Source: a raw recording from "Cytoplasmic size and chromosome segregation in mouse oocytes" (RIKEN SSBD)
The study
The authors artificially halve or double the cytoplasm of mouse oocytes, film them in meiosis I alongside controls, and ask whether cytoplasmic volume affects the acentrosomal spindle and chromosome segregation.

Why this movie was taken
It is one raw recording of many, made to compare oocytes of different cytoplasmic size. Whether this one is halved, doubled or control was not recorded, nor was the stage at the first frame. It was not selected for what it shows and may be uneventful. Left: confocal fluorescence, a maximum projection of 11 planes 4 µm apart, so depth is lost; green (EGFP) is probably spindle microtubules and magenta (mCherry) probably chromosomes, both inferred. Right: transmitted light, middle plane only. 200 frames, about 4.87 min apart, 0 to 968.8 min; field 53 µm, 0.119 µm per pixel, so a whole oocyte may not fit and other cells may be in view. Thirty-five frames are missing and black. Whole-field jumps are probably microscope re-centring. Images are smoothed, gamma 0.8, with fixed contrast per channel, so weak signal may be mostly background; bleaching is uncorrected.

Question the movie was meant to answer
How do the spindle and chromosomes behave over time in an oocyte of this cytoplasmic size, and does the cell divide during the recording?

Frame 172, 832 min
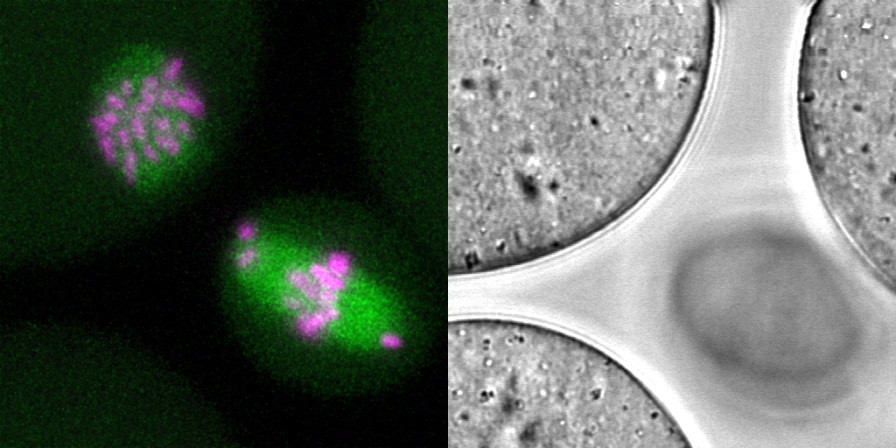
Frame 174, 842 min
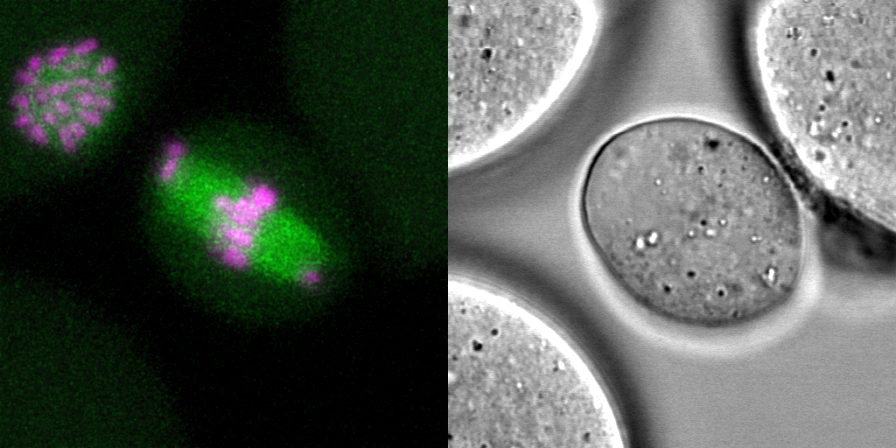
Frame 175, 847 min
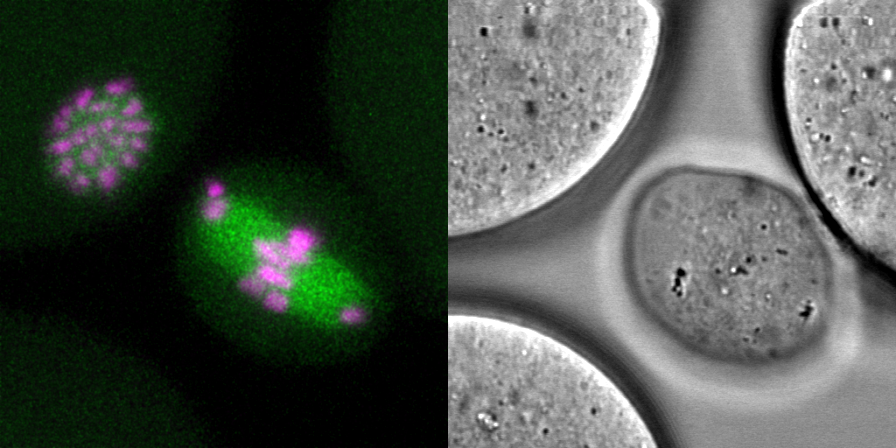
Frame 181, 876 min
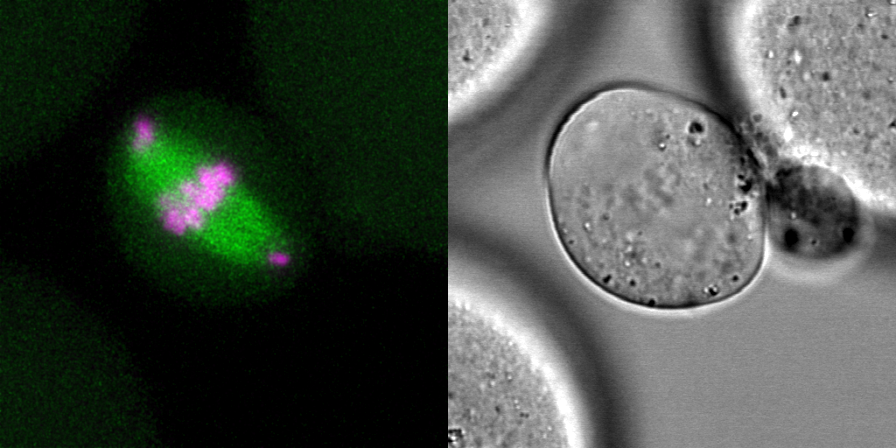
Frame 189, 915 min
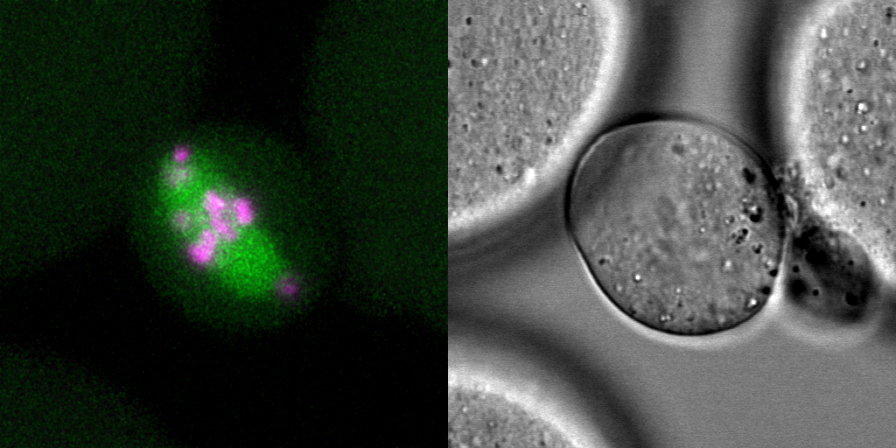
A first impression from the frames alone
Three chromosomes sit at the extreme spindle poles for over two hours. Seen: two bodies stay at one pole and one at the other from about 828 to 969 min, while the rest form one central belt. None visibly joins the belt, and neither anaphase nor a furrow appears. Known: polar chromosomes are normally carried to the equator by plus-end-directed motors such as CENP-E and by chromokinesins. Inference: attachment to one pole, weak polar ejection force, or poles jammed against the cell boundary could trap them. A cell of this size may build a spindle but lack what is needed to align every chromosome.

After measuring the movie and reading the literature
Stray chromosomes stay at one small cell's spindle poles
In one small cell, probably a polar body discarded by a mouse egg cell, a two-ended spindle gathers most chromosomes at its middle while about three stay at its tips for over two hours; why they stay is not known.

What decides the mechanism could not be tested: there is no marker for kinetochores, attachments, motors or viability, and only one cell shows the event. The observation stands; the cause does not.

Late in the movie the microscope re-centres on a small cell, about 27-29 µm across by its blurred green outline, beside an oocyte of about 60 µm. Its size and chromosome content suggest a first polar body. Its parent is unknown: the tracked oocyte's polar body left view for about 36 frames and a neighbour had one too.

The small cell holds a bipolar spindle with a central belt and stray chromosomes at both ends in 25 of 25 readable frames over about 136 min. The strays lie about 8-12 µm from the centre and none joins the belt. The lower body matches one oocyte chromosome in brightness (31.1 against a median of 31.2, 148 objects). The upper group equals about 2.5 and mostly shows two peaks. Three is the best count, four possible.

Could projection have made this? It cannot bring a belt chromosome to the poles of a side-on spindle, but it can put a chromosome lying above or below the pole on top of it, so exact contact with the pole is not shown. Planes 4 µm apart make single-body brightness fluctuate twofold. Smoothing and display scaling do not create separate bodies, and few pixels clip. Tilt inflated the outlying-signal measure in some oocyte frames (up to 0.32), so the comparison rests on side-on spindles: 0.11-0.18 in the small cell, 0.000 in oocytes. The same measure picks up polar bivalents in other2's early meiosis I and follows their clearance, though not smoothly.

It repeats in 0 of 3 other movies. One small cell in other3 became disorganised and its chromosomes clumped; the other2 polar body showed no clear spindle. No statement about small cells or polar bodies in general follows.

Uncorrected attachment to one pole is the simplest account. Crowding remains possible: stray edges lay 1-4 µm from the cell outline, though the upper gap widened later without release. Weak motors would look similar, as in mitosis without CENP-E (PMC5372006). The cell may be degenerating: its spindle bends and narrows and a dark body adheres. Lack of anaphase says little, because MII cytoplasm normally arrests (established knowledge). Size alone is a poor cause, since smaller oocytes are reported to biorient better.

The source abstract does not mention this and its full text was unavailable. Polar strays are a known kind; what remains is one unplanned example in a probable polar body.

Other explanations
1. Crowding at the cell boundary, about 15%. For: stray edge to cell outside is only 1.1-4.2 µm above (median 3.0) and 2.1-3.8 µm below (median 2.8); upper gaps were 1.1-1.8 µm in the sampled frames up to 182. Against: the upper gap later widens to about 3 µm without any return to the belt. The gap comes from blurred green in projection, so contact above or below the plane is not excluded.
2. Weak plus-end motors or ejection force, about 10% as sole cause. For: position and persistence resemble CENP-E perturbation in mitosis (PMC5372006). Against: most chromosomes are in the belt; no motor measured. It overlaps the main account.
3. Degenerating or light-damaged cell, about 12%. For: an adhering dark body, granules, a spindle that narrows and bends, and collapse of the other3 small cell. Against: the belt and a bright bipolar spindle persist.
4. Slow prometaphase that would have finished later, about 5%. In other2, polar bivalents left the poles by about frames 46-49 and all were aligned by frame 62. Here there was no net approach in 136 min, but spindle entry was not filmed.
5. Fragments, debris or single chromatids, about 3%. Against: one-dyad intensity.

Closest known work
NEAREST OPENED: PMC5372006 (opened, matching passages), review of congression. Same: chromosomes that go to the poles fail to congress within about 2 h when CENP-E is perturbed. Differs: mitotic cells with a known perturbation. Left as new: the same geometry, unperturbed as far as known, in one probable mouse polar body.
PMC7253481 (opened, passages): same laboratory and probes; MII spindle reformation, and chromosomes falling off spindles without Ndc80, in oocytes.
PMC4074394 (opened, passages): DMSO gives large polar bodies and 2-cell-like MII oocytes whose two halves can each extrude a second polar body; supports MII-like competence of a large sister cell, no polar strays in the passages read.
PMC3256179, PMC4757572, PMC12800424: opened in passages; division symmetry or cell and nuclear volume, no polar-body alignment result seen. PMC3179692: opened, no match to the words sought.
PMC8586017, PMC4282051, PMC12540835, PMC12540731: not opened, abstracts only; misalignment in oocytes or congression of polar chromosomes.
That mouse first polar bodies can hold MII-like spindles is recalled, not tested.

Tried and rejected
Debris or single chromatids: made unlikely by one-dyad intensity. Saturation, drift and missing frames: not the cause. Exact count of three: narrowed to three, possibly four. Same event in other movies: 0 of 3. Following the oocyte's own polar body to the late frames: failed. Classing the oocyte as halved or control from a diameter of about 60 µm: partial arcs, not decisive. Alignment of the oocyte in frames 172-174: discarded, as its spindle was seen nearly end-on. Nine literature searches found no direct report of chromosome strays in a polar-body spindle.

